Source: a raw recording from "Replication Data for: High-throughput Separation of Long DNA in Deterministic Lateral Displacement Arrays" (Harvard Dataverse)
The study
The authors push dye-stained DNA of different lengths through PDMS micropillar arrays and measure its sideways position at the outlet across flow speeds and concentrations. There are no cells; transport is passive.

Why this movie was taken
It is one of a series on purified phage lambda DNA (48.5 kbp) at 6 or 117 µg/mL and several pressures. This one is 117 µg/mL (above the overlap concentration) at 1000 mbar, mean gap speed about 8400 µm/s, in 5x TE, 3% beta-mercaptoethanol and Pluronic. Sample enters along one side beside DNA-free buffer; which side of the image that is, is not stated. Single panel, outlet region, flow bottom to top (inferred). Grey is widefield fluorescence of intercalating YOYO dye; pillars are unstained (pitch about 18 µm, gaps 2.8 µm, row shift 1/50). 10x, 1.6 µm/pixel; 220 consecutive frames, 101.7 ms apart, 18.82 to 41.10 s of a 60 s recording. Flow start time is unknown. With 100 ms exposures, moving DNA is blurred over many pillars and apparent motion may be aliased. Light smoothing, fixed contrast, gamma 0.7; brightness is not comparable between movies.

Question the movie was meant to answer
How is lambda DNA distributed across the array width at the outlet under these conditions, and does that distribution change over time?

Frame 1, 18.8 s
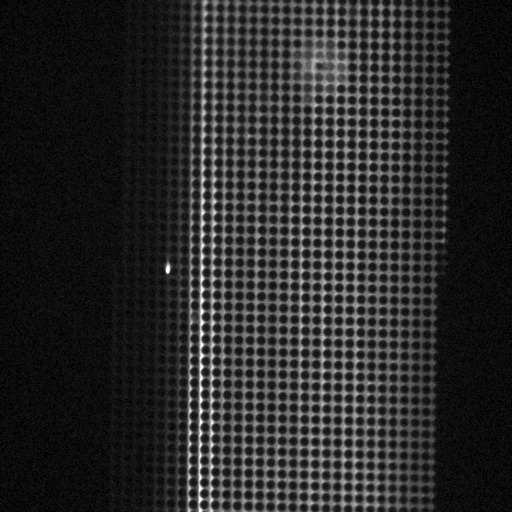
The system is a crowded solution of phage lambda DNA, driven passively through a forest of pillars. Each molecule is a flexible coil, about 1.4 µm across at rest in dilute solution, so an empirical rule for rigid particles (critical size roughly 0.6 µm here) predicts that pillars would bump it sideways along the tilted rows. DNA is soft, however: at this speed, shear in the gaps should far outpace the coil's relaxation and stretch it, and above the overlap concentration neighbouring coils also interact. The experiment asks where the molecules leave the array and whether that pattern holds.

At this first time point, flow appears already established, and the DNA occupies most of the array width. It is most concentrated in two or three lanes at one edge of the band, falls to a broad plateau with a few weakly enriched lanes, then thins over the last half-dozen lanes to less than half the plateau at the opposite wall (uneven illumination may contribute). Beyond the enriched lanes the signal drops abruptly to a faint flank, probably mostly buffer. If flow runs as inferred, the stepped array walls mean that bumped molecules, which follow the pillar columns, drift toward this flank, so the pile-up sits on the side where displaced DNA should collect; one frame cannot exclude a feed boundary. Single molecules are unresolved because each exposure spans many pillars of travel. A compact spot in the faint flank, sharp despite the flow, is probably stuck DNA or an aggregate; the diffuse patch within the plateau may be another deposit or a device defect.

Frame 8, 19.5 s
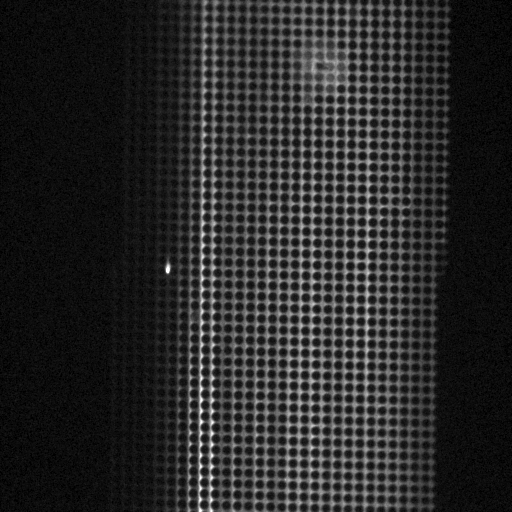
The DNA keeps its sharp boundary with the faint flank, but its loading of individual lanes is unsteady, with streaks of concentrated DNA riding through the array. Around 19.2 s DNA filled an extra lane just inside the enriched edge. That enrichment first occupied the upstream part of the field, was midway along by 19.3 s, and lingered only downstream at 19.4 s. If this is one streak, it travels at roughly 3 mm/s, plausible for DNA that rushes through gaps and slows between rows; it also supports the inferred flow direction, though aliasing remains possible.

By 19.5 s the outermost enriched lane is weaker, the lanes just inside the edge are partly depleted, and mid-plateau lanes are richer. DNA is thus probably being redistributed between lanes, through upstream concentration differences or collective elastic interactions between stretched, overlapping coils; the frames cannot separate these. The compact spot and the diffuse patch stay put, strengthening the case for stuck material.

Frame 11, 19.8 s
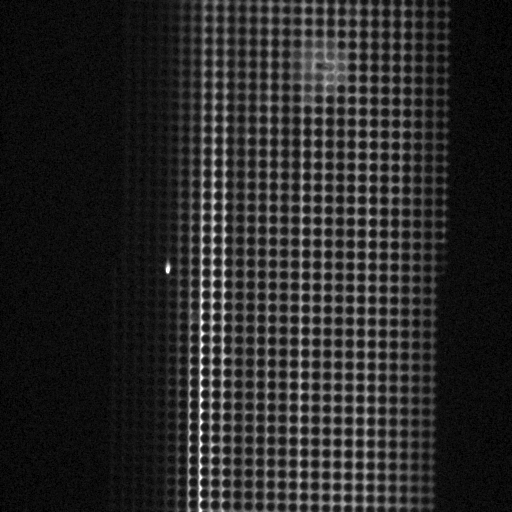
Another packet of concentrated DNA has crossed the array, so the earlier extra-lane event was not a one-off. At 19.7 s the lane just inside the two enriched ones was loaded only in the upstream part of the field; by 19.8 s that load lies mid-field to downstream, and upstream the lane has fallen back to about plateau level. Each trace begins roughly where the last ended, as expected if a short packet is smeared along its path during one exposure. That suggests about 4 mm/s, makes aliasing less likely, and means the true packet may be much shorter than its trace. A weaker packet advances similarly along a mid-plateau lane.

The packets keep to their lanes here, with no clear sideways transfer. This favours clumps already formed upstream, by uneven feed or by entangled, stretched coils gathering. The second enriched lane has thinned upstream while the outermost stays loaded, yet the sharp boundary holds: local loading fluctuates within a stable overall distribution.

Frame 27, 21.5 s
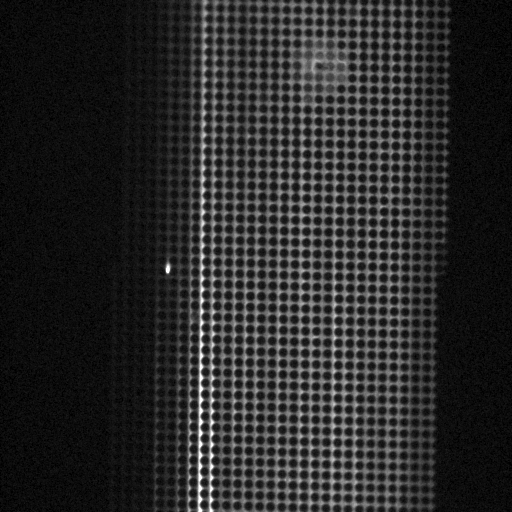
The array is holding a standing pattern with fast-changing contents. The outermost strongly enriched lane stays loaded throughout, whereas its inner neighbours fill and empty independently: at 20.1 s the third lane is rich while the second is unusually poor, at 20.3 s neither is rich, and a three-lane load occupies the upstream half at 20.7 s. By 21.5 s the second lane is loaded again, but only upstream, so probably another packet is arriving.

At the roughly 4 mm/s estimated earlier, DNA crosses this field in about 0.2 s, so the outer lane has been resupplied several times over. Its fixed position therefore argues against a passing clump and for a persistent cause, probably sideways displacement or a stable feed boundary, while the inner lanes reflect uneven, perhaps entangled, DNA supply. The enriched mid-plateau lanes also change.

The flank is not purely buffer: short streaks of faint DNA run along single flank lanes around 20.3 s, 21.1 s and again upstream at 21.5 s, each staying in its lane. The stuck spot and diffuse patch persist.

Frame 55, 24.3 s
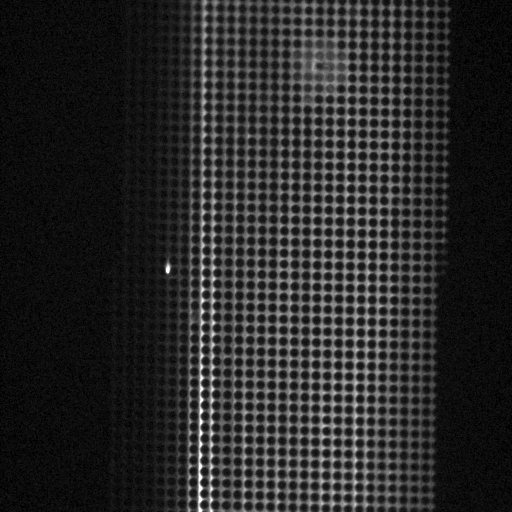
Little changes overall: the DNA band keeps its sharp edge, and the outermost strongly enriched lane stays loaded through many estimated transits, although it is somewhat weaker mid-field at 24.3 s than at 21.5 s. This again points to a maintained boundary with a fluctuating supply.

The lanes beside the rich edge now differ in what they carry. At 22.4 s the second lane is about 10% above its usual load while the third and fourth are depleted; at 22.9 s the third is the loaded one and the fourth runs poor; at 24.3 s the second is about average and the third carries only about three quarters of its usual load. Crowded, stretched coils may gather into one lane from its neighbours somewhere upstream, but the lane that fills is not always the same and no sideways transfer is visible, so uneven feed explains the combinations as well.

Mid-plateau enrichment still shifts between lanes. The flank leak is intermittent: faint packets run along one flank lane around 22.5 s and 23.9 s, and that lane is quiet again by 24.3 s. Both deposits remain lodged.

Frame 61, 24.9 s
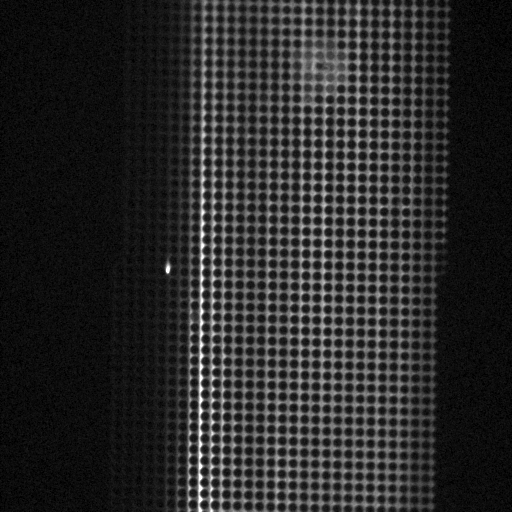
The DNA still leaves the array in the same lateral profile, while short packets run through it in single lanes. The clearest is mid-plateau: at 24.7 s one lane is loaded only upstream, by 24.8 s that load lies further downstream, and at 24.9 s the lane is back near plateau level over most of that stretch. Weaker loads advance similarly along two other mid-plateau lanes at 24.3 to 24.5 s. The packets are therefore not confined to the boundary, which favours concentration fluctuations, probably from uneven feed or transient entanglement of crowded coils, throughout the DNA stream. They stay in their lanes, so any sideways gathering still seems to happen upstream.

Near the edge, the third lane fills around 24.7 s beside lanes poorer than the plateau, repeating the earlier pairing of rich and depleted lanes without revealing its cause. The second lane is less heavily loaded by 24.9 s, but the outermost lane stays rich and the boundary does not move. Only local loading changes, not the overall distribution.

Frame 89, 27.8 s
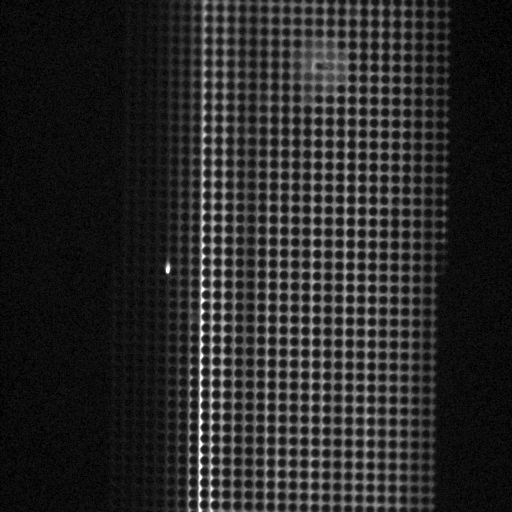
The DNA keeps leaving the array in the same overall profile, and the new evidence concerns how long one lane can stay rich. The third lane is loaded from about 25.7 to 26.5 s, roughly a quarter above its usual level and for several estimated transits, so this is sustained supply or a train of packets. By 26.9 s it has emptied upstream while the second lane is rich instead. From 27.3 s the third fills again, and at 27.7 to 27.8 s a DNA-poor stretch two lanes further inside, in the fifth lane, moves through the field; the second lane is then only average. The depletion here therefore accompanies the loaded third lane.

A rich lane with poor lanes a little further inside is compatible with stretched, overlapping coils gathering upstream, but uneven feed is not excluded. In quadratic pillar arrays, more concentrated lambda DNA formed device-wide elastic waves with vortices between pillars (PMC10893274); here the streaks follow the lanes, with no such banding visible, though long exposures could hide fast motion. The outermost lane stays rich and the boundary fixed, again pointing to steady displacement or a stable feed edge.

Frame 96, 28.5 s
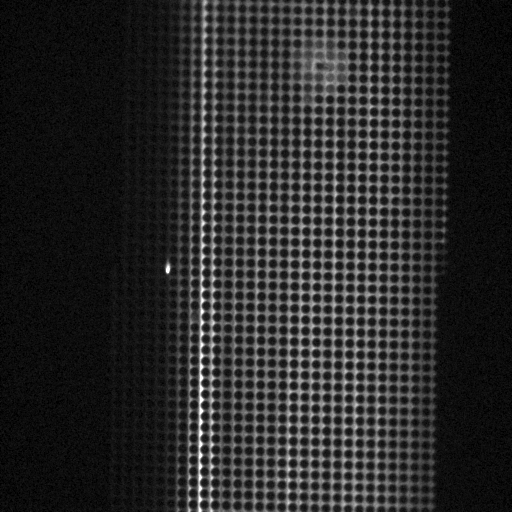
The DNA renews its local loading within a few tenths of a second, while its overall outlet profile stays put. The DNA-poor stretch seen in the fifth lane at 27.8 s is carried out as a unit: by 27.9 s the lane has refilled upstream but is still about a quarter short downstream, and by 28.0 s it is back to normal over most of the field. Depleted stretches thus travel at the same speed as packets.

By 28.5 s the main change is in the third lane, which carries only about two thirds of its usual load along the whole field, beside a second lane that is merely average and therefore stands out. A mid-plateau lane is also loaded mainly upstream, probably a new packet entering.

A rich-looking lane beside a poor one can thus arise from loss in the neighbour alone, without extra DNA being gathered; uneven feed explains that at least as well as interaction between stretched coils, and no sideways transfer is visible. The flank lane just outside the rich edge carries slightly more DNA downstream than at 27.8 s, so the boundary probably leaks a little, but its position does not shift. Both deposits remain lodged.

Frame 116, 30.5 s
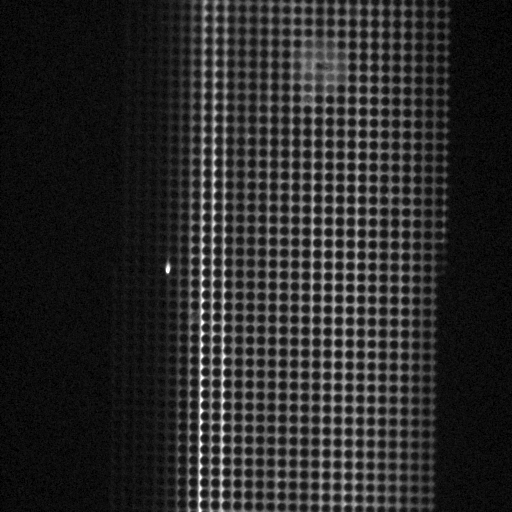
The DNA keeps the same overall outlet profile while the inner lanes near its rich edge unload and reload. The outermost enriched lane carries DNA throughout, but the second weakens by 29.5 to 29.8 s, when the profile here is close to one rich lane beside the plateau. The second lane is slightly richer again at 30.2 s. By 30.5 s it is loaded mainly downstream, while the third is loaded along the whole field and most strongly upstream; the lanes just inside are at most slightly poorer.

That staggered pair could look like DNA switching lanes as it travels. More probably they are separate packets, the tail of one leaving as another arrives, since no continuous crossing is visible and earlier packets kept to their lanes. With so little depletion beside them, these loads give no clear sign that DNA was drawn from neighbouring lanes, and uneven feed is enough to explain them.

Single-lane loads also appear in the plateau at 28.8 and 29.5 s, then fade. Around 29.9 to 30.2 s a faint packet runs along one flank lane, about doubling what that lane usually carries. The boundary holds position and both deposits stay lodged, so supply fluctuates without a lasting shift in distribution.

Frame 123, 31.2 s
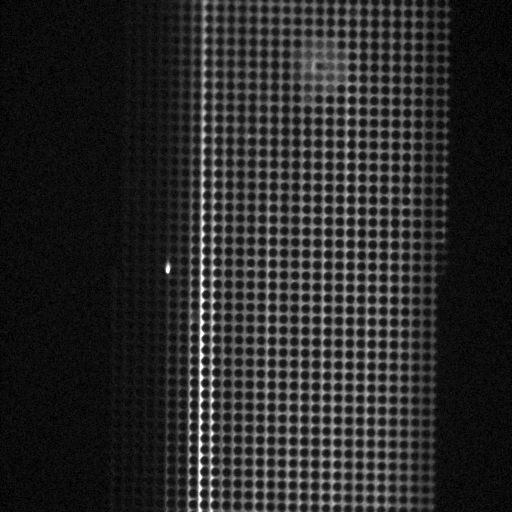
The DNA packet in the third lane keeps to its lane as it travels, which supports the earlier reading that the staggered loads at 30.5 s were separate packets, not DNA switching lanes. At 30.6 s the third-lane load has moved from the upstream half to mid-field and beyond, while the second lane's downstream load has largely gone. By 30.7 s the third lane is near plateau level, consistent with the transit speed estimated earlier.

The second lane then refills from upstream, weakens around 31.0 s, and by 31.2 s is rich again from upstream to mid-field, with poorer lanes just inside. Rich and poor lanes are thus already paired as the DNA enters this field, so gathering of crowded coils, if it occurs, probably happens earlier; uneven feed remains possible.

Outside the rich edge, flank lanes carry slightly more DNA upstream at 31.2 s, another weak leak. The outermost enriched lane stays loaded and the boundary fixed, so the overall outlet distribution persists.

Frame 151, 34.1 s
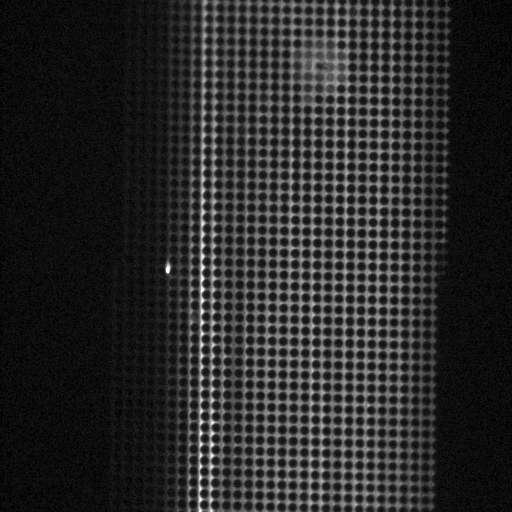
The DNA keeps the same outlet profile, but even the outermost enriched lane, the steadiest so far, fluctuates in how much it carries. It is strongly loaded at 31.2 s, a little weaker mid-field at 31.7 s, strong again at 32.7 to 33.2 s, and weaker by 33.6 to 34.1 s. The second lane follows a similar course, rich at 32.7 to 33.2 s and lower at 33.6 s, so the two edge lanes probably share one fluctuating supply and are not trading DNA with each other. A steady displacement process or feed boundary probably fixes where DNA collects, while that supply sets how much arrives. The third lane behaves separately, running roughly 10 to 15% below its usual load for most of this stretch, far longer than one estimated transit.

By 34.1 s, the fourth lane, a little further into the plateau, is depleted from the upstream half to mid-field. Depletion near the rich edge has thus recurred while that edge was relatively weak, so poor lanes do not simply mirror a stronger neighbour. This weakens, without excluding, local gathering as their explanation. The upstream flank leak of 31.2 s has faded, though faint packets pass along a flank lane at 33.6 and 34.0 s, and both the boundary and the deposits stay put.

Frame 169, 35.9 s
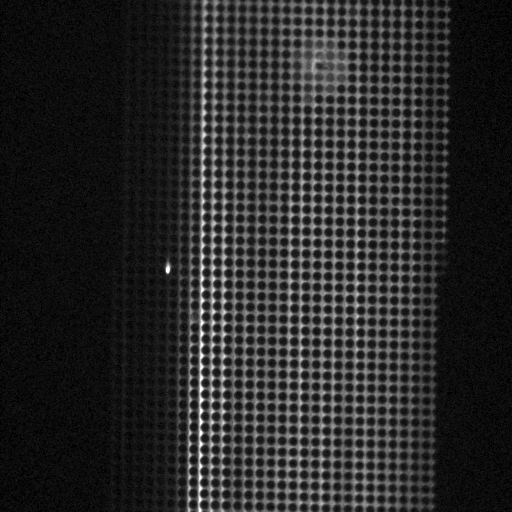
The DNA near the rich edge changes lane by lane within the same outlet profile. At 35.0 and 35.6 s the outermost enriched lane dominates and the second is weaker; at 35.3 and 35.9 s the third lane is loaded along much of the field, with the second near its usual level. Because these states are several estimated transits apart, each is probably fresh fluid, not DNA crossing between lanes in view. The third lane shows the widest swings, from about a quarter below its usual load at 35.0 s to well above it at 35.9 s, while the outermost changes little, so nothing here requires the edge lanes to trade a shared supply.

Poor lanes do not track the edge either. At 34.4 s the outermost, the third and several lanes inside are all below their usual load, so this stretch of the stream is generally DNA-poor; at 35.0 s the outermost is normal to strong and only the third and fourth lanes run low. That mixture fits uneven feed at least as well as local gathering of stretched, overlapping coils. By 35.9 s two mid-plateau lanes are enriched, and the nearer flank carries less DNA than at 34.1 s, apart from the lane right beside the rich edge, which is fuller upstream. The boundary's position and both deposits are unchanged.

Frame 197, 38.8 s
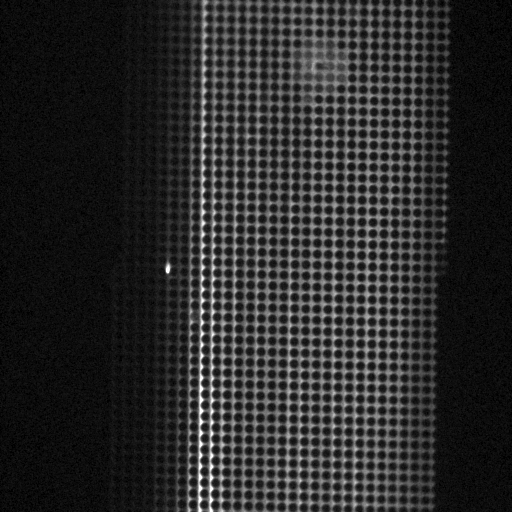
The DNA near the rich edge now enters its longest loaded state so far, within the same outlet profile. The third lane stays about a quarter above its usual level from 35.9 to 37.7 s, roughly eight estimated transits, and fills again at 38.0 to 38.3 s. The lane just outside the outermost enriched one is also fuller, most clearly around 36.1 to 36.7 s and 37.1 to 37.3 s, so the concentrated edge has widened on both sides while the outermost lane stays about as loaded as usual. A state this long cannot be a single passing clump; it needs a sustained supply from upstream.

Poor lanes appear inside it: mainly the fifth lane at 36.4 s, and a strip from the fifth to the seventh lane at 38.3 s. Stretched, overlapping coils may gather into the third lane upstream at the expense of that strip, though uneven feed could still produce the pairing. By 38.8 s the second lane is rich upstream, and the lanes that were poor have refilled, the fourth and fifth even above their usual load.

Faint packets run along a flank lane at 36.4 to 36.6, 36.8 to 37.1 and 38.4 to 38.7 s. The mid-plateau enrichment of 35.9 s has faded. The boundary and both deposits remain fixed, so this is fluctuation, with no lasting redistribution of DNA.

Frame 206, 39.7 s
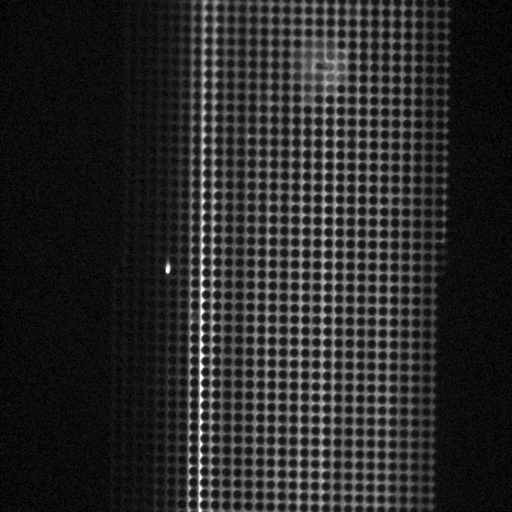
The crowded DNA sends another rich packet down the second lane, together with a loaded third lane and followed by a DNA-poor stretch further inside. The load entering at 38.8 s fills the second lane by 39.0 s, when the third is also about a fifth above its usual level, while a strip centred on the sixth lane becomes depleted upstream. That depletion lies further downstream at 39.1 and 39.2 s, and by 39.4 s the strip has largely refilled and the second lane has returned to average. At 39.7 s the second lane's load lies mainly downstream, but now the third lane is itself poor, along with the fourth and fifth upstream.

The two sequences thus differ in which lane is drained. The first fits gathering of stretched, overlapping coils into the second and third lanes; the second looks more like a general shortage behind a packet, which uneven feed could deliver.

A mid-plateau lane is also enriched by 39.7 s, and it runs through the diffuse patch. Fine detail in the patch strengthens at the same moment, as it has done several times before, so this is probably DNA passing the patch, with no need for newly snagged molecules. The outermost lane stays rich and the boundary fixed.

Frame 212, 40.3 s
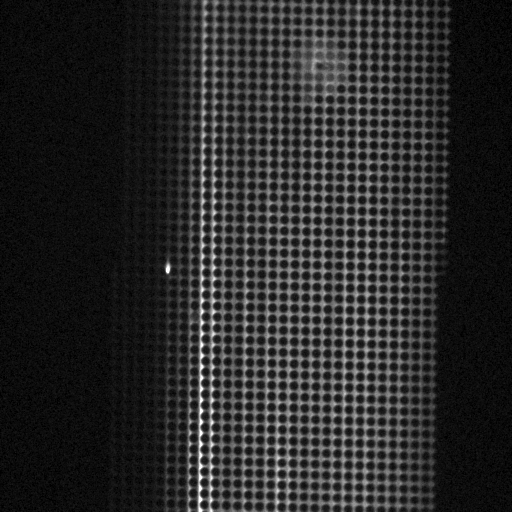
The crowded DNA leaks most strongly into the flank just now. From 39.8 to 40.2 s a packet runs along a lane four lanes outside the rich edge, entering upstream first and filling the whole length by 39.9 s; it about doubles that lane's usual load, yet still carries far less than the plateau. It lasts longer than one estimated transit and keeps to its lane, so some DNA travels well beyond the main boundary, in the direction pillars would bump it, without the boundary itself moving.

Inside the edge, the previous second-lane packet has nearly gone by 39.8 s. New DNA enters the second lane upstream at 40.0 s and keeps it slightly above its usual load there and in mid-field through 40.3 s. Meanwhile the third and fourth lanes stay mostly 5 to 20% below theirs, a broad shortage that outlasts any one packet and so fits uneven supply more easily than draining by a passing load.

The mid-plateau enrichment is carried out, and another lane is loaded far upstream by 40.3 s. The fine detail in the diffuse patch fades as the enriched lane passes, as expected if moving DNA caused it. The outermost lane stays loaded, so the overall distribution persists.

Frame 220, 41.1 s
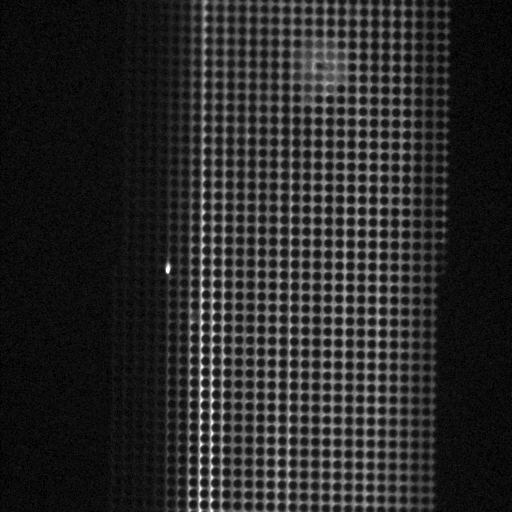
The DNA near the edge runs briefly poor, then recovers. The second lane falls to about 10% below its usual load by 40.6 s; at 40.7 s the third and fourth lanes are about a quarter down upstream, the same shortage spans the field at 40.8 s, and by 41.0 s they have largely refilled. Rich and poor edge lanes fall together here, so this shortage is probably uneven feed. The mid-plateau packet entering at 40.3 s crosses mid-field at 40.4 s and is largely gone by 40.6 s. By 41.1 s the second lane is reloaded upstream, and the nearest flank lanes carry slightly more DNA there, another weak leak.

Over these 22 s, roughly a hundred estimated transits, local loading fluctuates continually, but the DNA keeps the same asymmetric outlet profile: a concentrated edge at a boundary that moves by less than one lane, beside a broad plateau. The average lane behaviour differs between the two. Fluctuations in the edge lanes leave the field in the lane where they entered, as displaced molecules should. In the plateau a sizeable part leaves one lane further from the flank, about what the 1/50 row shift predicts for undisplaced, zigzagging molecules. The steady edge is thus probably DNA in displacement mode beside a mixed plateau, although the feed position is not seen.

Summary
Crowded lambda DNA is carried passively through the pillar array. Pillars can bump coils sideways, but strong shear probably stretches them, and neighbouring coils also interact, although 117 µg/mL is only just above overlap (about 100 µg/mL, implied by PMC10893274). From 18.8 s the DNA already forms an asymmetric outlet profile: a faint flank, a sharp boundary, one to three concentrated lanes, then a broad plateau that thins toward the opposite wall. This profile persists to 41.1 s, roughly a hundred field transits.

Within it, local loading changes continually. Packets and DNA-poor stretches advance at about 3.6 mm/s (19.7–19.8, 24.7–24.9, 27.7–28.0 s). The two outermost rich lanes tend to rise and fall together; the third varies most, and once stays loaded for nearly 2 s (35.9–37.7 s). Faint packets repeatedly run along flank lanes, most strongly at 39.8–40.2 s. A compact spot and a diffuse patch stay lodged; both also appear at the same places in recordings at 10 and 20 mbar, so they are persistent deposits or device features.

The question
The DNA leaves across roughly three quarters of the array width. It is most concentrated at the edge facing the flank, about 1.6 times the plateau in the outermost rich lane (clipping at the brightest points makes this a minimum). It is even across the middle and falls below half the plateau at the opposite wall, though uneven illumination may add to that. The boundary moves by less than one lane in 22 s, and total signal varies by only a few per cent. The movie therefore answers clearly for shape and stability over these 22 s. Cause is answered only in part: the array geometry and flow direction show that bumping carries DNA toward the flank, so the pile-up is on the displaced side. At 10 and 20 mbar the lanes beside the opposite wall are nearly empty, whereas here they are well filled, which suggests less complete displacement at high speed. Start-up and inlet are not seen, fluorescence is not calibrated to concentration, and blur hides single molecules.

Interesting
1. When the third lane is rich, the fifth and sixth lanes tend to be slightly poorer at the same moment or 0.1–0.2 s later (r about -0.45, in both halves of the movie; 27.7, 38.3 s). Rich second-lane loads show no such relation. Overlapping coils may gather upstream and drain nearby lanes, or the feed may vary this way. Confidence is high in the correlation and low in the cause. Imaging upstream at millisecond exposures and repeating at 6 µg/mL would test it; uneven feed should appear at the inlet.

2. Edge-lane fluctuations stay in their lane across the field, but in the plateau part of them shift one lane away from the flank, about what the 1/50 row shift predicts for zigzag motion (small particles zigzag, large ones are bumped: PMC7770818). Displaced and undisplaced DNA may thus coexist at this speed. Confidence is high in the asymmetry and moderate in the reading. Tracking sparse, differently dyed lambda would show whether single molecules switch modes.

3. The third lane's 2 s loaded state, and its low state from about 31 to 35 s, outlast a transit many times over. Slow changes in feed or a fluctuating obstruction upstream could cause them. Confidence is high that they occur and low in origin. Simultaneous inlet and outlet imaging would locate the source.

